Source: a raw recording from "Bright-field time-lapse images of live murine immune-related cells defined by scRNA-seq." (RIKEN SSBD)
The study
The depositors filmed single live mouse cells in bright field (Nikon Ti2-E, 20x objective), then isolated each with an automated cell picker and profiled it by single-cell RNA sequencing, which gave the cell its type. One set covers three cell lines (T cell, leukemia, hematopoietic progenitor); the other covers primary peripheral blood mononuclear cells (CD4+ T, CD8+ T and B cells).

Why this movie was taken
It is one of many recordings in the blood-cell set, pairing a live image series with a sequencing-based identity; it was not chosen for any event. It shows one primary CD8+ T cell. There is no fluorescent marker: grey level is optical contrast and depends on focus. One focal plane, 30 frames, 1 min apart, 0 to 29 min. The field is 32 x 32 µm, enlarged 4x (bicubic) from 100 x 100 pixels to 0.08 µm per pixel, so fine detail is limited; contrast is fixed and no frames were dropped or averaged. The crop appears to be re-centred on the cell in each frame (inferred), so travel across the dish cannot be read. No treatment or control is recorded; medium, temperature and substrate are unknown.

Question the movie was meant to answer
What do the shape, outline and internal texture of a live CD8+ T cell look like over about half an hour, and do they change?

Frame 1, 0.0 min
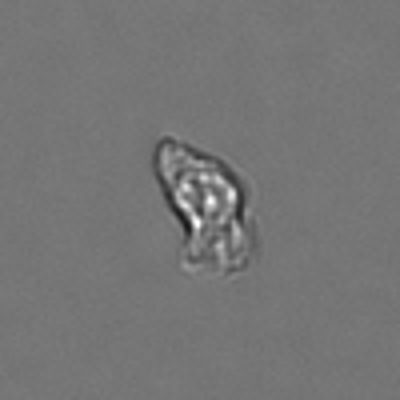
This is a single primary CD8+ T cell from mouse blood, a small lymphocyte in which a large nucleus is surrounded by a thin layer of cytoplasm. In suspension such cells are typically round. When they polarise, actin polymerisation pushes out a thin, ruffling front, while myosin II contracts the cortex and gathers the rear into a uropod. In vivo, this shape lets T cells crawl through tissue and scan other cells for antigen. The recording asks how stable that architecture is over half an hour in an unlabelled cell whose identity comes from sequencing.

The cell is already polarised: it is about 12 µm long and 6–7 µm wide, with two unlike ends. One end is a smooth, tapered, sharply bounded lobe; the other spreads into a low-contrast, ragged-edged skirt with ridges, as expected of a thin, ruffled lamella. Between them, a rounded, granular body about 5 µm across probably holds the nucleus, and the cell narrows where the skirt begins. I would guess the skirt is the front and the taper the uropod, but one frame cannot settle direction, and the thin end could also be partly out of focus. The intact outline and asymmetric shape suggest a living, active cell rather than a resting sphere.

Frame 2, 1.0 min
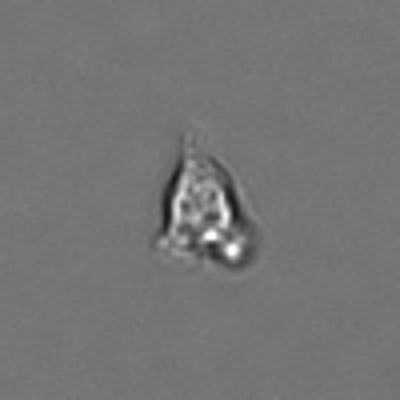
Within a minute the T cell has rebuilt both ends, so its cortex is being remodelled quickly and its polarity is not fixed. The broad skirt has mostly given way to a compact, rounded knob about 3 µm across beside a smaller, flatter lobe. The knob's bright centre and dark rim suggest thick cytoplasm that bends light like a lens, probably a retracted or folded ruffle, or a bleb where pressure has pushed out weakly attached membrane. The neck has gone, and the granular body now widens straight into this end, making a bell-shaped cell.

The opposite lobe has lost its smooth, blunt tip and ends in a faint, narrow extension. This could be a tail drawn out as the body moves away, or a thin new protrusion, with the knob becoming the rear. The second reading would reverse my guess about front and back, which is now less secure. Focus may exaggerate the knob's brightness, but it cannot explain the new outline.

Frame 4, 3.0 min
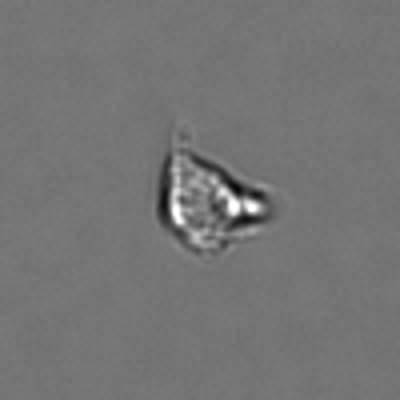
The T cell keeps one end steady while its opposite side is rebuilt every minute, which fits a contractile rear and a searching front. By 2 min the knob and side lobe had been absorbed into a smooth oval about 10 µm long. By 3 min the cell has a stout projection about 3 µm long, nearly at right angles to the old axis, and a low ruffled fringe persists at the broad end. Such turnover probably means that local actin polymerisation, or blebbing driven by cortical pressure, repeatedly starts protrusions that myosin contraction then withdraws. The projection's bright core and dark sides suggest thick cytoplasm rather than a flat lamella, though one-minute sampling cannot separate a pseudopod from a bleb.

The thin, blunt-tipped extension stays at the same end throughout, so I now favour a tail or adhesive tether over a new leading protrusion. Its steady direction also argues against the whole cell simply turning in the plane, although rolling about its long axis remains possible.

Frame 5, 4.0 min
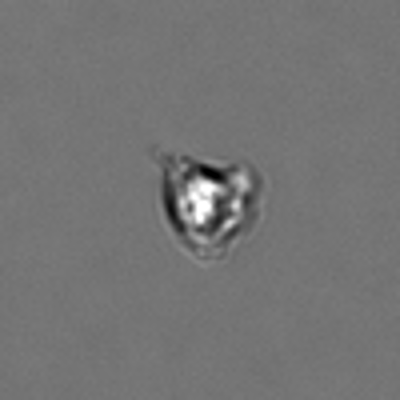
The T cell has shortened its stout side projection and gathered into a compact, heart-shaped body about 8 by 9 µm. The same flank now carries a broader, low-contrast lobe that continues as a thin rim toward the fringed end. Probably myosin contraction drew much of the thick cytoplasm back while actin polymerisation spread a flatter ruffle there, although the projection may simply have flattened and widened. The centre is much brighter and its fine granularity is partly lost, as expected if the contracted cell stands taller and focuses light more strongly; part of it is saturated and a focus shift could add to this, so the texture itself may not have changed.

The tail-like extension persists but is shorter and finer. Its base and the lobe have both moved round the outline in the same direction, by some 20-40°, with the tail itself bending further. The cell has therefore probably turned in the plane, which weakens my earlier argument against turning, and the lobe is more likely the old projection remodelled than a new one. A flexible tail or tether still fits best.

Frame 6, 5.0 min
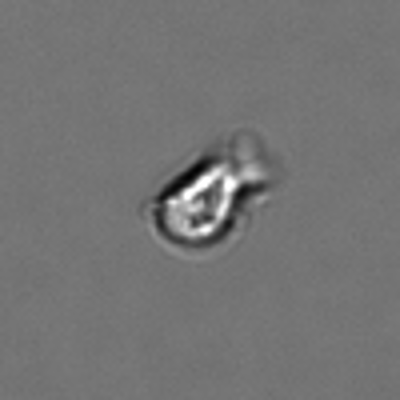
The T cell keeps its thick protrusion on the flank that carried the broad lobe at 4 min, lengthening it again while the cell goes on turning. It is now pear-shaped, about 11-12 µm long including its protrusions: a smooth, rounded body 5-6 µm wide narrows to a neck, beyond which a soft, roughly 3 µm lobe and a smaller side flap stick out. Actin-driven growth of the earlier lobe, with myosin squeezing the cortex behind it, would explain the extension. Since 3 min the protrusion has moved about 45° round the outline and the tail's place some 70-80°, in the same direction, so part of the apparent re-polarisation is probably in-plane turning. The lobe is blurred, so it probably lifts out of the focal plane rather than lying flat. A necked knob could instead be a uropod, so front and back remain unsettled.

The fringed end is now smooth and tightly rounded, and the tail shows only as a small nub at the body's edge; it may have shortened or left the focal plane. Internal texture has returned as the bright centre fades, consistent with a less heaped-up cell or a focus change.

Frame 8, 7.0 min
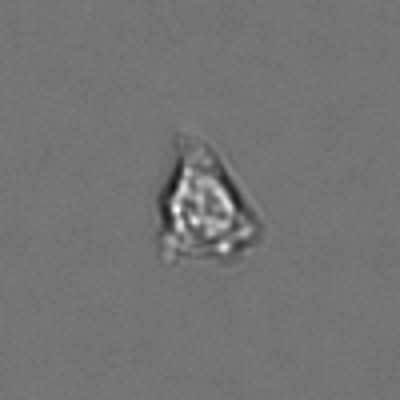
The T cell keeps a three-cornered layout, but probably turns by about a quarter of a circle while its thick protrusion thins or shrinks. By 6 min the blurred lobe had drawn in to a thick, bright knob against the body, the rounded end had flattened, and a fine extension about 2 µm long stood where the nub had been, so the tail had not been lost. By 7 min the cell is about 10-11 µm long, with a thin, ragged apex and a low-contrast, beaded fringe along a base about 8-9 µm wide.

Turning the 6 min outline by about 90° lays its extension on the apex, its knob on a bright-spotted corner of the base and its third corner on the other. A turn therefore explains much of the change without a wholesale rebuilding, although one-minute gaps leave new growth possible, and actin-driven ruffling probably supplies the beaded fringe. The weaker bright-and-dark relief would fit a thinner cell, but the footprint is about a tenth smaller, so a general spreading is unlikely and a focus change may contribute. A granular oval about 5 µm across, probably the nuclear region, now stands out. With thin protrusions at opposite ends, the cell shows no single dominant front.

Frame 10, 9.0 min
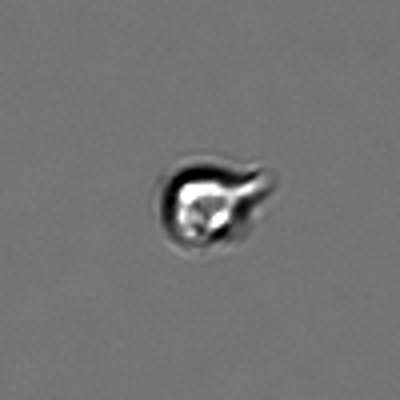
The T cell has rounded its body behind a single protrusion, probably because myosin contraction of the cortex drew in the scattered ruffles. By 8 min the beaded base had become a smooth, rounded end with only a thin rim, and a blunt, low-contrast knob about 2 µm wide stood where the ragged apex would lie if the cell had turned by some 40°. By 9 min the body is a compact 6-7 µm, with one tapered projection about 3 µm long and a faint lobe low on the same flank.

The 8 and 9 min outlines match closely after another turn of about 40°, so the projection is most likely the same knob, stretched as the cell turns, rather than a new outgrowth. Its form fits either a contracted uropod or a pseudopod, so one clear axis still does not reveal the front. The footprint has barely changed since 7 min, so the rounding redistributes the outline more than it shrinks the cell. The much stronger relief resembles 4 min, but the broad halo and saturated light and dark areas point to defocus, so neither a taller cell nor a loss of granularity is established.

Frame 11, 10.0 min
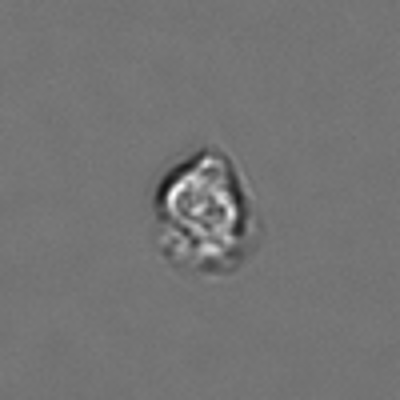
The T cell has relaxed from its contracted state and spread again within a minute, this time on one side, probably as cortical tension fell and actin polymerisation pushed out a new ruffled sheet. It is now a teardrop about 10 µm long and 7-8 µm wide: a smooth, blunt taper at one end and, at the other, a low-contrast skirt of two or three lobes reaching 2-3 µm beyond the body. The skirt includes the flank where the faint lobe lay at 9 min, so that lobe may have been its start.

The narrow projection is gone; it may have shortened and swung into the present taper, or been withdrawn. A granular oval about 5 µm across, probably the nuclear region, is visible again. Weaker relief fits a flatter cell, though better focus would also sharpen it.

This layout resembles 0 min, suggesting the cell can return to a taper-and-skirt polarity between contractions. The skirt is again the likelier front, but without displacement this stays a guess.

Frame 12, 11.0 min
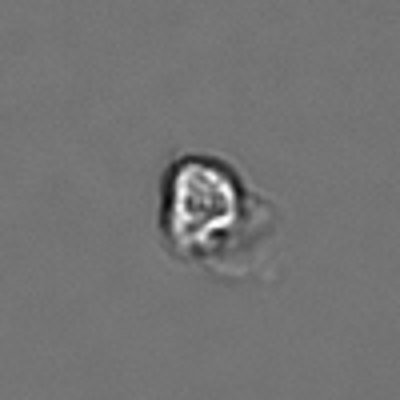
The T cell has concentrated its spreading on one flank, where the lobed skirt has given way to a thin, veil-like sheet reaching about 3-4 µm beyond the body. Branched actin polymerisation under the membrane probably drives this, flattening some lobes while those on the other flank shrink to a narrow rim. The sheet's faint contrast and fine, uneven edge fit a ruffled lamella better than a pressure-driven bleb, which would usually be rounded and smooth. Its shift from the cell's end toward one side could be new growth or partly in-plane turning.

Meanwhile the opposite taper has been drawn in, leaving a smooth, strongly outlined body about 7 by 8 µm, as expected if myosin tightens the cortex away from the protrusion. Contraction and spreading therefore seem to coexist in different regions of the cell. This is the clearest candidate front so far, but there is no distinct uropod opposite it and travel remains unreadable.

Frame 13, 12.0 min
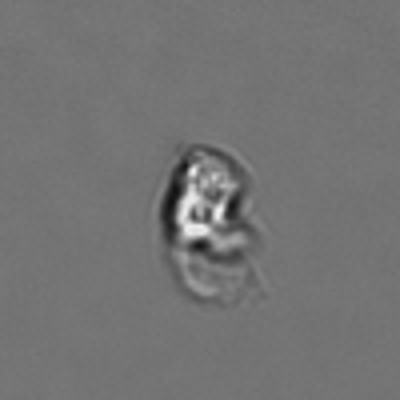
The T cell has brought its spreading edge into line with its long axis, replacing the flank veil with a broad, rounded lobe about 4-5 µm long and 6 µm wide at one end. Probably actin polymerisation became concentrated at this end while the neighbouring part of the sheet was withdrawn or folded. A thick, low-contrast ridge at the lobe's base would fit such a fold. The lobe's low contrast, with curved ridges near its margin, suggests a thin, ruffled lamella, although in-plane turning could explain part of the shift.

The body has lengthened and narrowed to about 6-7 µm, making the whole cell about 13 µm long, as expected if cortical tension along its sides accompanies extension at the end. Fine, straight lines about 2-3 µm long beside the former sheet could be retraction fibres, hinting at adhesion, or simply sheet edges. The lamella is now the strongest candidate front, opposite a blunt end with no distinct uropod.

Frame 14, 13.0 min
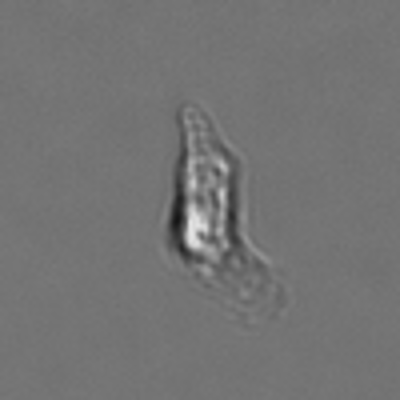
The T cell has stretched into its most elongated, clearly two-ended shape so far, probably because a front that grips or pushes forward is pulling against a rear that lags. In one minute it has lengthened from about 13 to 18 µm, while the body has narrowed to about 5-6 µm. The lamella now reaches about 6 µm beyond the body and bends toward the flank that carried the veil at 11 min; its faint, rippled margin still fits thin, actin-driven ruffling.

The formerly blunt opposite end has drawn out into a granular taper about 4 µm long, the best uropod candidate yet, although a second protrusion would look similar. Weaker relief and an elongated granular interior suggest that the cell is flatter and the nucleus may be stretched along the axis. The lamella's new flank has a straight border like the lines at 12 min, so those were more likely sheet edges than retraction fibres.

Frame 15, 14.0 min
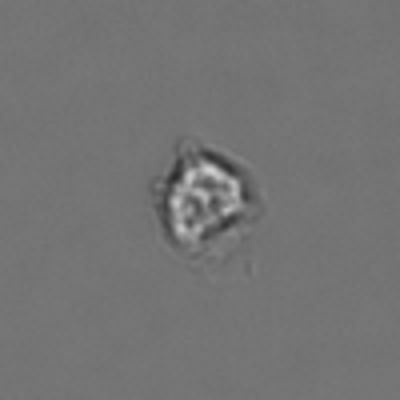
The T cell has recoiled from its stretched state, shortening from about 18 to 12 µm in a minute, probably because its drawn-out end lost its grip or was hauled in by myosin contraction. The granular taper has shrunk to a nub of about 1 µm, and the body is now a compact, angular 7 by 7-8 µm. A very faint, uneven sheet still reaches about 3 µm from the side that carried the lamella. Losing the taper while keeping some sheet fits a rear catching up with a front, as in a crawling cycle, but the lamella has also shrunk or thinned, so a general collapse of polarity is possible.

The granular interior has become broad and rounded, suggesting that any nuclear stretching was elastic and reversible. Its coarse, sharp mottling shows that compaction need not erase texture, which supports defocus and saturated brightness as the main causes of the smoother look at 4 and 9 min. Small nubs at other edges may be retraction remnants or tiny blebs.

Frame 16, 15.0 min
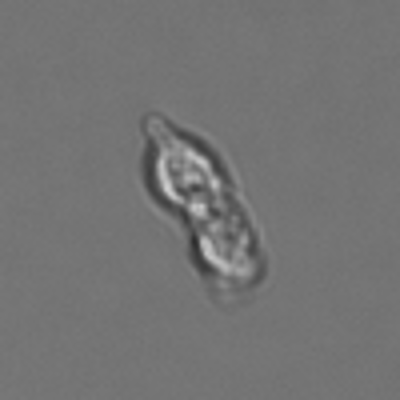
The T cell has re-extended within a minute, from about 12 to 17 µm, probably because cortical contraction drove cytoplasm along the axis into a new thick lobe. This lobe now fills the side where the faint sheet lay, and only a low-contrast fringe of 1-2 µm remains beyond it. The footprint has grown by about half, so the cell has probably flattened as well as lengthened. The change fits a crawling-like cycle in which a thin front advances and the cell body flows in behind, so the collapse of polarity I allowed at 14 min was at most brief.

A waist about 5 µm wide, indented mainly on one flank, separates two granular lobes about 6 µm across. It could be a local band of myosin contraction or a bend; the nucleus may be deforming through it, but its border is not resolved. Such a fast change without prior mitotic rounding argues against division. At the opposite end, a blunt 2-2.5 µm projection has probably grown from the 14 min nub, making it a plausible uropod.

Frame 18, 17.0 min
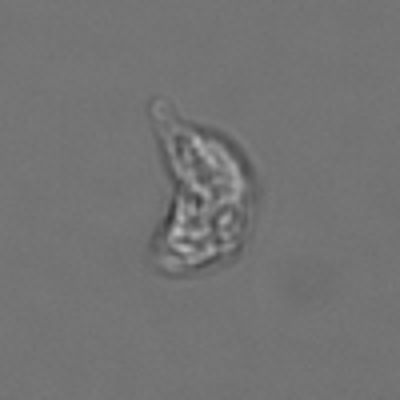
The T cell is steering its broad end while its narrow end holds, the pattern expected when actin-driven protrusion shifts from side to side ahead of a stable, contractile rear. By 16 min the cell has folded at the former waist into a near right angle, with a wide, granular lobe swung toward the flank opposite the 15 min indentation. By 17 min that lobe has been drawn in or redirected, and the cell is a crescent about 14 µm long, bent the other way, with a thin rim around its broad end. Rolling about the long axis could also reverse the bend.

The narrow projection persists, now about 2.5-3 µm long with a slightly swollen tip, which strengthens the uropod reading. The waist at 15 min may therefore have been the start of bending rather than a fixed contractile ring. Weak relief suggests a flatter cell, though focus may contribute; a ring about 2 µm wide near the broad end could be a vacuole or membrane fold.

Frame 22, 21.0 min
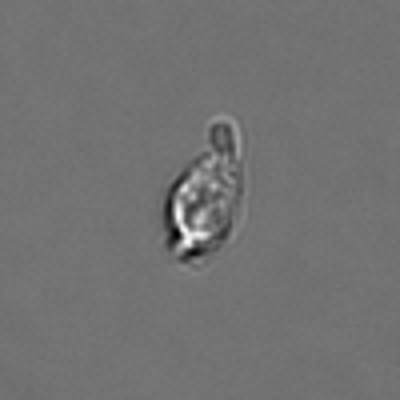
The T cell is stretched again at 18 min and then gathers itself in over the next three minutes, probably because its two ends pull against each other until one lets go or myosin hauls it in. At 18 min it is straight, about 17 µm long, with most of the granular material, probably including the nucleus, in the broad lobe beyond a waist 3-4 µm wide. The narrow projection seen at 17 min persists beyond the thinner half, ending in a pale, rounded tip about 2 µm across. By 19 min the cell has collapsed into a 6-7 µm body. A faint, straight-edged sheet and a stubby projection lie on the side the thin half occupied; they could be remnants being drawn in or new actin-driven growth, as could a two-pronged flap elsewhere.

A wedge about 13 µm long follows at 20 min, with flaps around its base and a smooth knob about 3 µm long at its narrow end. By 21 min the flaps are mostly gone, leaving a teardrop with the knob and a small nub opposite. The footprint has fallen by about a third since 18 min, so the cell has probably thickened as it shortened. The knob's lack of granules fits a bleb, an actin-rich pseudopod or a uropod. It lies on the same side as the earlier projection and may be its continuation, but the 19 min collapse breaks the trace.

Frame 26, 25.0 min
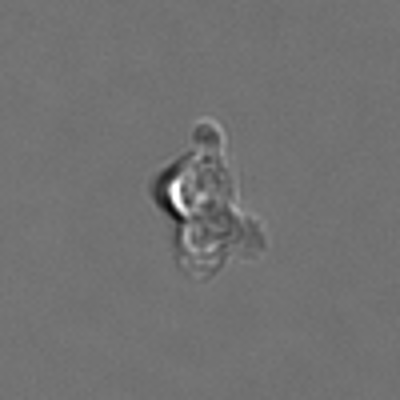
The T cell now holds one end steady while rebuilding the other every minute, the clearest rear-and-front pattern so far. The smooth knob, present since 20 min, persists throughout, shortening from about 3 to 2 µm. Its neck is drawn thin by 23 min and is broader again by 25 min, as if tension across it changes. In other cells blebs expand within about half a minute and retract over 1-2 min [PMC4632591], so I now favour a uropod, held by myosin and possibly adhesion, over the bleb I allowed at 21 min. Its apparent lack of organelles leaves some doubt, because chemokine-polarised naive CD8+ T cells gather endo-lysosomes at the uropod [PMC13503823].

Opposite the knob, actin polymerisation probably builds the lobed fringe at 22 min, which is largely withdrawn by 23 min as the cell compacts. Ruffled flaps return by 24 min. By 25 min the cell is about 13 µm long, with a waist, a granular lobe edged by a faint, layered skirt and a thin side flap. Cytoplasm, perhaps with part of the nucleus, may be flowing past the waist behind two competing protrusions, but one strongly shaded flank bulge suggests uneven thickness or rolling.

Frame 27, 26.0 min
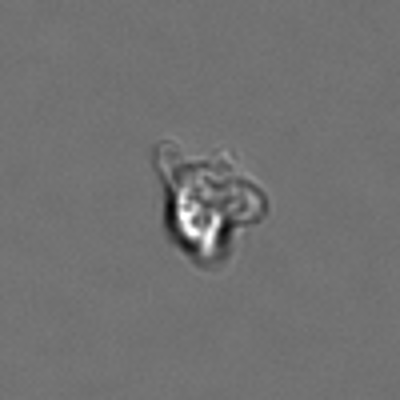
The T cell has bent sharply and probably turned partly in the plane, rather than building a wholly new set of protrusions. The knob, shaded flank bulge, granular lobe and a small peak possibly left from the side flap keep the same order around the outline, but all have swung the same way: the knob by about 40°, the others by nearer 80-100°. This mismatch implies a real bend, probably from uneven myosin contraction or steering by the lobe, and leaves the knob no longer opposite it.

The lobe, now about 3.5 µm across and mottled inside, has lost its layered skirt and gained a firm, rounded edge, as expected if cytoplasm fills it while thin ruffles are withdrawn. The bulge has become a blurred, strongly shaded end, probably thick and lifting out of focus.

The knob is paler and slimmer. If it is the same structure, the uropod reading survives, but the steady rear-front axis of 25 min does not.

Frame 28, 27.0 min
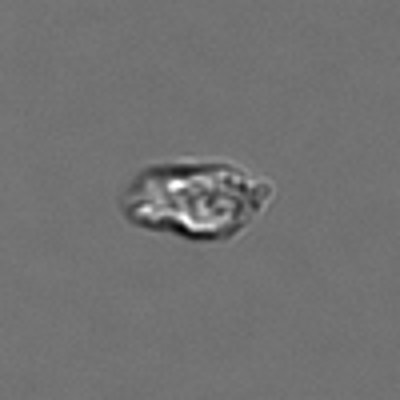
The T cell has undone its bend within a minute and stretched into one axis, probably because the uneven cortical contraction that folded it relaxed or evened out, drawing the lobe and the thick, lifted end back into the body. It is now a spindle about 12 µm long and 6-7 µm wide. Its relief is more even and its outline sharper, as expected if the raised end has come down toward the focal plane, although rolling could do the same.

A coarse, rounded interior about 4-5 µm across, probably the nuclear region, lies toward one end. That end carries a small, beaded nub of about 1.5 µm, while the other is a softer, shallowly notched lobe that could be a low-contrast front.

The slender knob cannot be followed with confidence: it may have been absorbed, or have shortened into the nub, which lies where the knob would be if the cell had turned by about 100°. The uropod I favoured at 25 min is therefore not demonstrably stable beyond the six minutes from 20 to 26 min, and the front is again unsettled.

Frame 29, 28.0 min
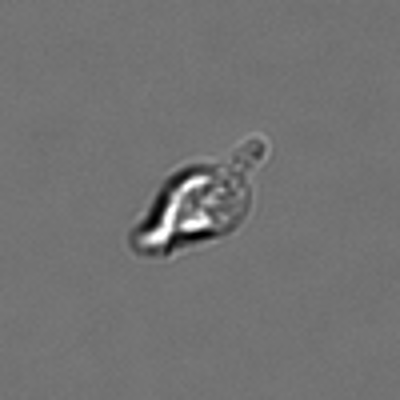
The T cell has pulled back into a strongly two-ended shape, probably because myosin tightened the cortex around a rounded body while cytoplasm was pushed or drawn out at both poles. It has lengthened from about 12 to 14 µm. The beaded nub has most likely grown into a finger about 3.5-4 µm long and 2 µm wide, since it keeps its place beside the granular body as the axis turns by roughly 35°.

Small granules line the finger's base, so cytoplasm appears continuous into it. That fits a uropod or pseudopod better than a newly formed bleb, which is often clear at first. Its likeness to the 20-26 min knob makes the nub a more plausible remnant of that knob, but the identity is unproven.

The soft, notched lobe has narrowed into a blunt, strongly shaded taper, weakening its case as a flat front. This end is probably thick or lifted, as the granular body and finger stay in sharper focus, so the cell may be tilted.

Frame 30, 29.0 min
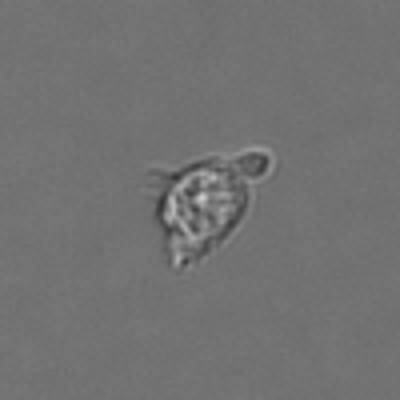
The T cell has drawn in and settled flatter, probably because myosin contraction or lost grip withdrew its thick, lifted end. It shortens from about 14 to 12 µm, and the shaded taper gives way to a thin, ragged wedge with a small dark granule. The strong relief vanishes and a mottled oval about 5-6 µm across, probably the nuclear region, sharpens; this supports the tilt suggested at 28 min, though rolling could do the same.

The finger has become a smooth knob about 2.5-3 µm long, its basal granules apparently drawn back into the body. Its survival favours a uropod over a short-lived bleb. The knob and wedge swing in opposite directions, so the cell bends rather than simply turning.

Two or three faint threads, about 2 µm long, extend from one flank. They could be retraction fibres, which would imply adhesion, or filopodia growing out.

Over 29 min, the cell remodels almost every minute while staying intact; polarity recurs, but no lasting front is demonstrated.

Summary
This CD8+ T cell behaves like a contractile bag with an actin-driven edge. Polymerising actin probably pushes out thin ruffles, while myosin tightens the cortex, withdraws protrusions and moves cytoplasm. These roles are inferred from shape, as no molecule is labelled.

The cell starts with a taper and ruffled skirt (0 min). Through 9 min it stays fairly compact, with several competing protrusions, and part of its changing layout is probably in-plane turning, notably between 6 and 7 min. From 10 to 13 min spreading becomes concentrated in one lamella, and the cell stretches to about 18 µm. It recoils to 12 µm by 14 min, then is extended and bent from 15 to 18 min (14-17 µm). During 15-18 min its footprint is about 40% larger than in the first ten minutes and its relief falls to the lowest of the movie, fitting a flatter cell. It collapses again at 19 min. A smooth knob is present from 20 to 26 min, mostly opposite a changing, ruffled end. That axis is lost by 27 min. A similar finger or knob is present at 28-29 min, perhaps the same structure. Polarity therefore recurs, but no lasting front is shown.

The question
The movie partly answers it. For this cell, shape and outline clearly change almost every minute: skirted (0 min), three-cornered (6-7 min), elongated with a lamella (13 min), teardrop with a knob (21 min), and rounded with a knob and threads (29 min). The outline stays intact, with smooth, sharp borders beside thin, ragged ones. The interior is usually mottled, often with a 5-6 µm oval that is probably the nucleus. Texture changes are less certain, because defocus, saturated brightness, thickness and rolling alter it too. Three other CD8+ cells from the same set remodel in a similar way, so the behaviour is not peculiar to this cell, but so few cells in unknown conditions cannot show what is typical, and re-centring hides whether these changes produce travel.

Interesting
1. A smooth, apparently granule-free knob persists from 20 to 26 min, longer than the 1-2 min over which blebs usually retract [PMC4632591], and narrow projections with blunt tips also appear at 1-6 and 15-18 min. One narrow pole may persist longer than the shapes suggest, being lost from view when the cell turns or contracts. Similar knobs recur in the other CD8+ cells viewed, which favours a uropod. I have good confidence in the 20-26 min persistence, low in molecular identity and in continuity with the other projections. Imaging every few seconds with labelled actin, myosin and CD44 or phosphorylated ERM proteins would test this.

2. The cell twice loses an elongated shape within a minute: from about 18 µm at 13-14 min, and from about 17 µm at 18-19 min after staying extended or bent since 15 min. This could reflect adhesive ends pulling against each other until one releases; human naive T cells adhere only intermittently to ICAM-1 [PMC10562802]. I am confident of the shortening, less so of adhesion. Interference reflection imaging with uncropped tracking, on adhesive and non-adhesive surfaces, or with myosin inhibited, would test it.

3. The cell is never a resting sphere in the frames seen, although unstimulated naive CD8+ T cells can be roughly circular until a chemokine polarises them [PMC13503823]. Of the three other CD8+ cells, one rounds up at intervals and the others are also mostly polarised, while a B cell from the same set stays nearly round in most frames. That could reflect T cells' response to the medium, surface or handling, or an activated or memory state in this cell. Confidence is low. Its paired transcriptome, compared with those of rounder CD8+ cells filmed under the same conditions, could test this.

